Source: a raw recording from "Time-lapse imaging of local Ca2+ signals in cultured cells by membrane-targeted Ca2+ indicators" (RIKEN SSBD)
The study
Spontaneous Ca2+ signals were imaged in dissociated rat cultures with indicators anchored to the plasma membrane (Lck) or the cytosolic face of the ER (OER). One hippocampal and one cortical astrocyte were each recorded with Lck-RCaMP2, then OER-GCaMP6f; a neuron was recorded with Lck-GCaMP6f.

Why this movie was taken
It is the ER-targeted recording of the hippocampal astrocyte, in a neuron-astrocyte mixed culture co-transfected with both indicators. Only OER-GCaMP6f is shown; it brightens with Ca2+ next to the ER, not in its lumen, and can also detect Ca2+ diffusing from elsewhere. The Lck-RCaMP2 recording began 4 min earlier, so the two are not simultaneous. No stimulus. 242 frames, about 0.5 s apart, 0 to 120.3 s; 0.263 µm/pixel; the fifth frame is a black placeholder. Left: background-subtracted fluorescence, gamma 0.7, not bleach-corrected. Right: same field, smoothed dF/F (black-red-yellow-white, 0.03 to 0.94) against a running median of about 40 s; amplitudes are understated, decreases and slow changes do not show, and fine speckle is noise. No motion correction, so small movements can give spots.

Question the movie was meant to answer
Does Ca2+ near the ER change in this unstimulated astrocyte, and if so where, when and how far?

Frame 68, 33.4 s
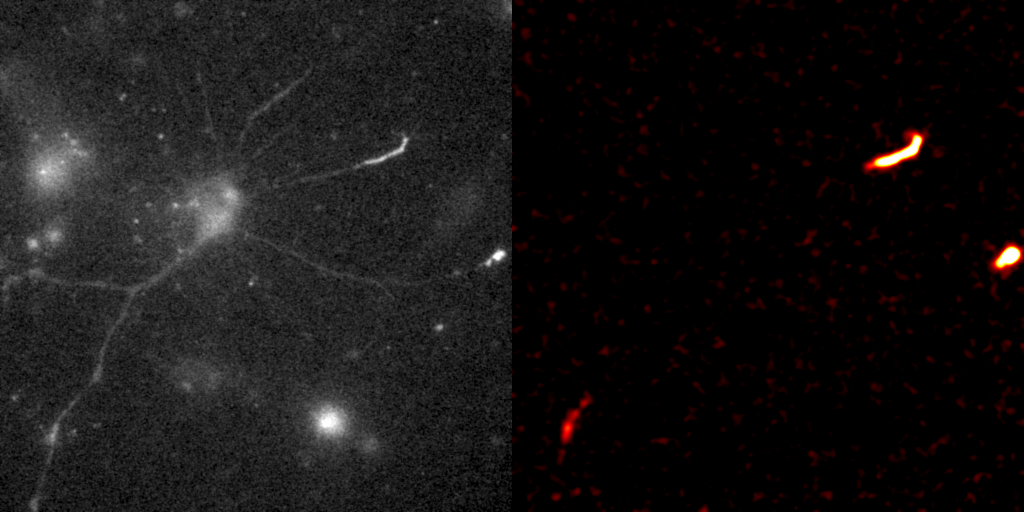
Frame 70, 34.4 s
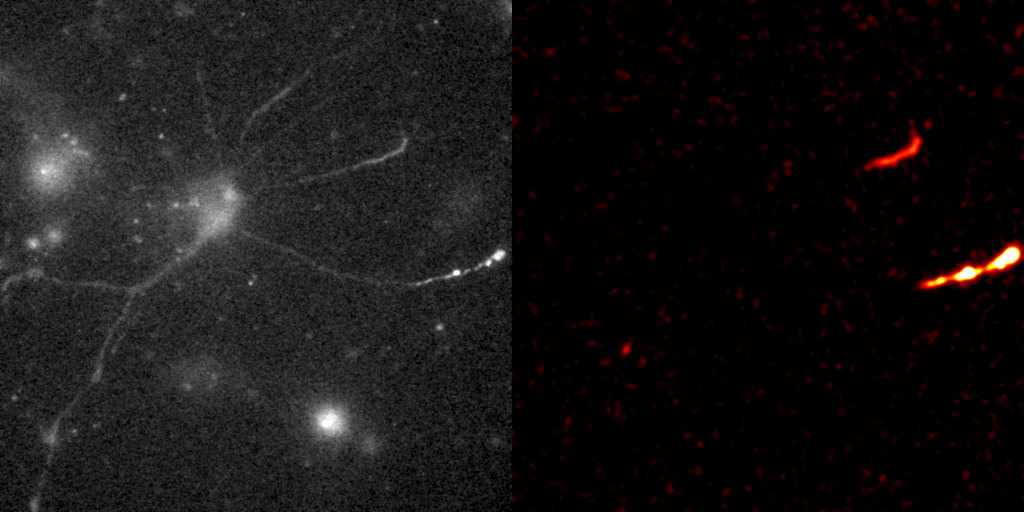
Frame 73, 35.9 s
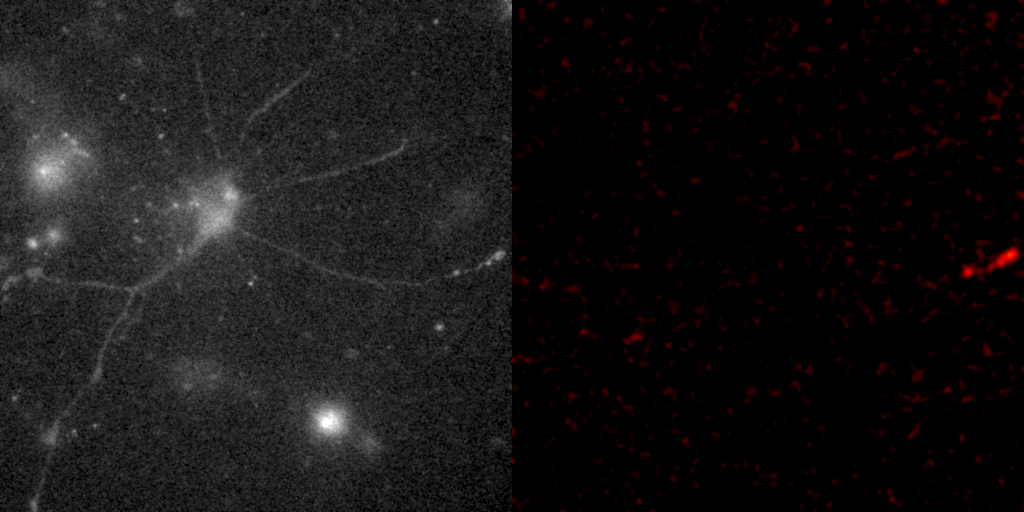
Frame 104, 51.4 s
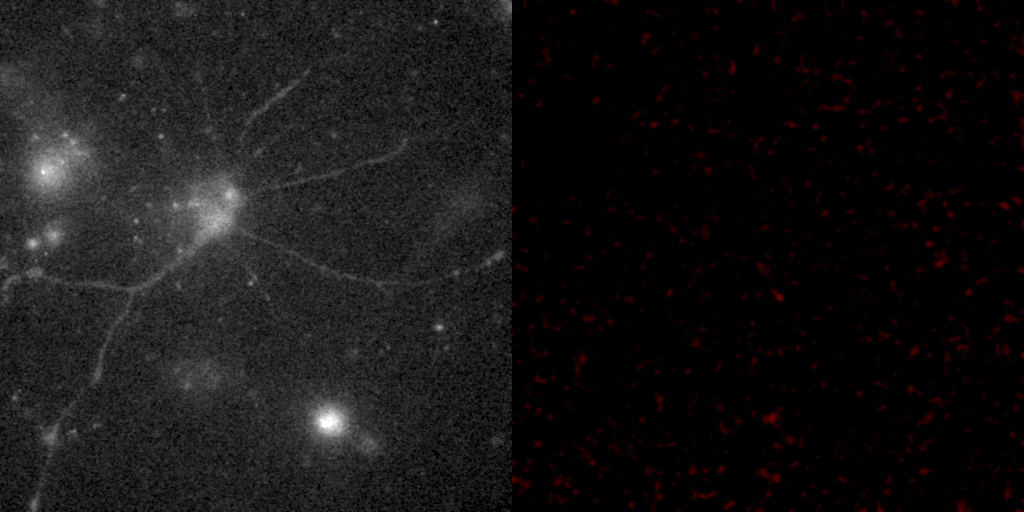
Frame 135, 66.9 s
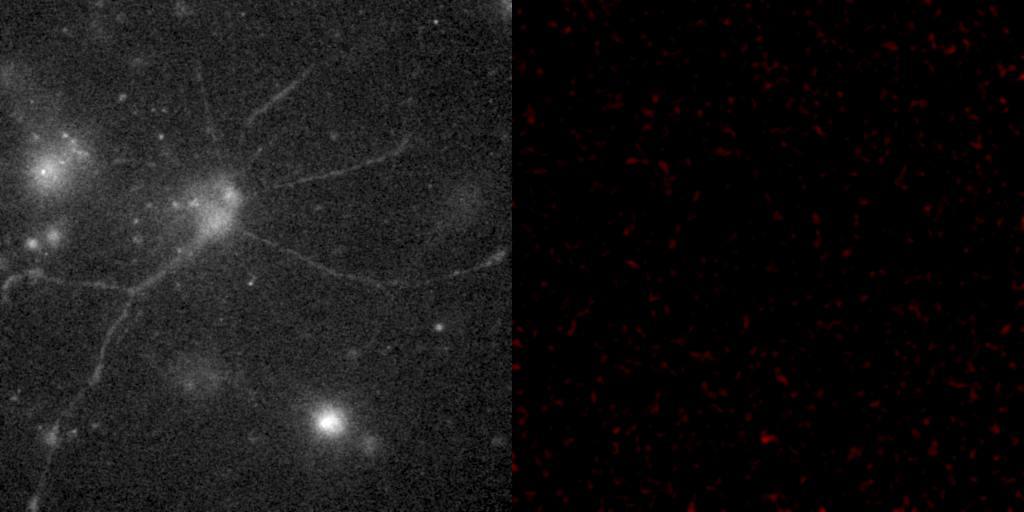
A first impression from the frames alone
Somaward Ca2+ fronts start fast, slow down and fail before the soma. Seen: OER-GCaMP6f fronts travelled tens of µm toward the soma in three processes. Each slowed (about 30 to 10 µm/s in the beads, about 10 to 3 µm/s in the bent-tip arm, about 9 to 7 µm/s in the upper branch), halted within its process and then collapsed in place. Known: regenerative IP3 receptor release should keep a steady speed while each cluster is recruited. Inference: excitability or IP3 falls along the path, so distal processes may be protected from signalling to the soma. Repetition in three processes makes a shared rule more likely than chance.

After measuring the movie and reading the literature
Calcium waves stop short of astrocyte cell body
In one resting astrocyte, none of 16 brief calcium events near the ER was seen to enter the cell body, but the reported slowing of the waves cannot be told apart from waves of steady speed that simply stop.

What counts against a strong reading comes first. There is one cell, four usable waves and two frames per second. The tests that would identify a cause (IP3, receptor maps, refractoriness, ER continuity) cannot be run on these files.

Stopping is real. None of 16 OER event segments and none of 20 Lck segments had an edge inside the soma outline, although some came within 2 to 6 um. No soma tile exceeded 3.8 sd. In the OER movie an added strip of dF 0.06 would have been found in 92% of trials, and process events had dF of 0.1 to 0.7. A weaker or out-of-focus response remains possible.

Slowing is not established. All four waves end with a step shorter than their fastest at the lowest threshold, and the upper wave has shorter late steps at every threshold. That favours the first reader. But simulated constant-speed waves that stop abruptly, placed in real noise, do this in 85 to 100% of runs, and at 20 to 30 um/s look strictly slowing in 66 to 100%. The sign is therefore not diagnostic. The bead front starts slowly at all thresholds, which the reader left out; the bent-tip front does so only at the lowest. An Lck wave in the bead process speeds up. Direct speed-law fits were inconclusive.

A permanent loss of excitability toward the soma is also unlikely at most stops. In OER, tissue beyond the stop fired alone at other times for three of four waves, with Z from 18 to 31. The fourth, the listed bent-tip wave of frames 178-184, had no clear OER event beyond its border and faded gradually; the earlier Lck movie has signal a few um beyond it. Momentary refractoriness or lower IP3 at the time is not excluded.

Raw-data processing matters. No projection or averaging made the waves, and drift is negligible. Display clipping, however, flattens much of the upper wave and parts of the bead wave, so the level amplitude I had cited is trustworthy mainly in the bent-tip process.

My inference is that regenerative events stop at variable borders. Patchwise recruitment is a possibility seen robustly in one of three listed waves. ER release is not proven by an ER-anchored sensor.

The nearest paper opened, PMC11089000, already reports distal hippocampal astrocyte events that decay before the soma; abortive waves are a known class (PMC4300085). The record says nothing on fronts and its paper was not found. What is left is a small in-culture example, and imaging at 20 Hz or faster would be needed to test slowing.

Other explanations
1. Truly decelerating fronts from falling IP3 or excitability (15%). For: late steps shorten in 4 of 4 waves at 4 sd; bent tip 178-184 fades; exponential slowing fits the upper wave slightly better (1.2 against 1.4 um). Against: simulated constant-speed waves give the same sign; beads start slow at all thresholds; an Lck wave speeds up.
2. Patch-by-patch (saltatory) recruitment with uneven delays (15%). For: the bead front is slow-fast-slow at 4 and 8 sd, and constant-speed simulations start that slowly in only 0 to 4% of runs. Against: robust in 1 of 3 listed waves; the bent-tip slow start vanishes at 8 sd.
3. Passive diffusion from one source (2%). Against: 10-15 um in one frame; relative amplitude stays at 5 to 6 over the first 11 um of the unclipped bent-tip wave 67-69.
4. Movement or display artefact making the waves (below 1%): drift and Z exclude it. Display clipping does distort amplitudes.
5. A somatic response hidden by out-of-focus light (3% as the whole explanation): not excluded below dF about 0.04.

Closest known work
Nearest: PMC11089000 (opened, passages read). Hippocampal astrocytes in mice; some events start in distal processes, decay and fail to activate the soma, read as thresholded centripetal propagation. Same: failure before the soma. Differs: in vivo, slower, depends on arousal; the passages read give no front-speed profile.
PMC4300085 (opened, passages read): model of abortive and propagating IP3-receptor waves; wide cluster spacing, strong pumps or low IP3 favour abortion; speeds of 15 to 40 um/s quoted for non-egg cells. Differs: not astrocyte processes.
PMC6284150 (opened, passages read): reviews work in which larger core events are much commoner in major processes than in the soma. Differs: a compartment model, no single fronts.
Left as new: at most an ER-anchored example with front positions in one cultured cell.

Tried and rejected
Speed-law fits: for bent67 constant-speed and accelerating fits tie (1.13 um), upper slightly favours slowing (1.23 against 1.38), beads favour accelerating (2.36) and fit badly throughout. The synthetic controls recovered their family by small margins. Dropped as inconclusive.
Level amplitude up to the border: weakened. Up to 80% of samples near the centreline are clipped in the first 13 um of the upper wave, 50% at the bead tip and 37% near 14 um; bent-tip waves are nearly unclipped. Clipped stretches cannot show whether amplitude falls.
Half-maximum onset jumps are also affected by clipping and are not used as evidence of jumps.
"Two of the three began slowly", from my first draft: withdrawn, since the bent-tip slow start appears only at 4 sd.
"All three processes fire beyond the stop": narrowed to 3 of 4 waves in OER; bent tip 178-184 is not among them.
Data processing: left-panel intensities were gamma-inverted, lightly smoothed and 8-bit clipped; there is no projection or frame averaging. Frame 5 was replaced by frame 4.

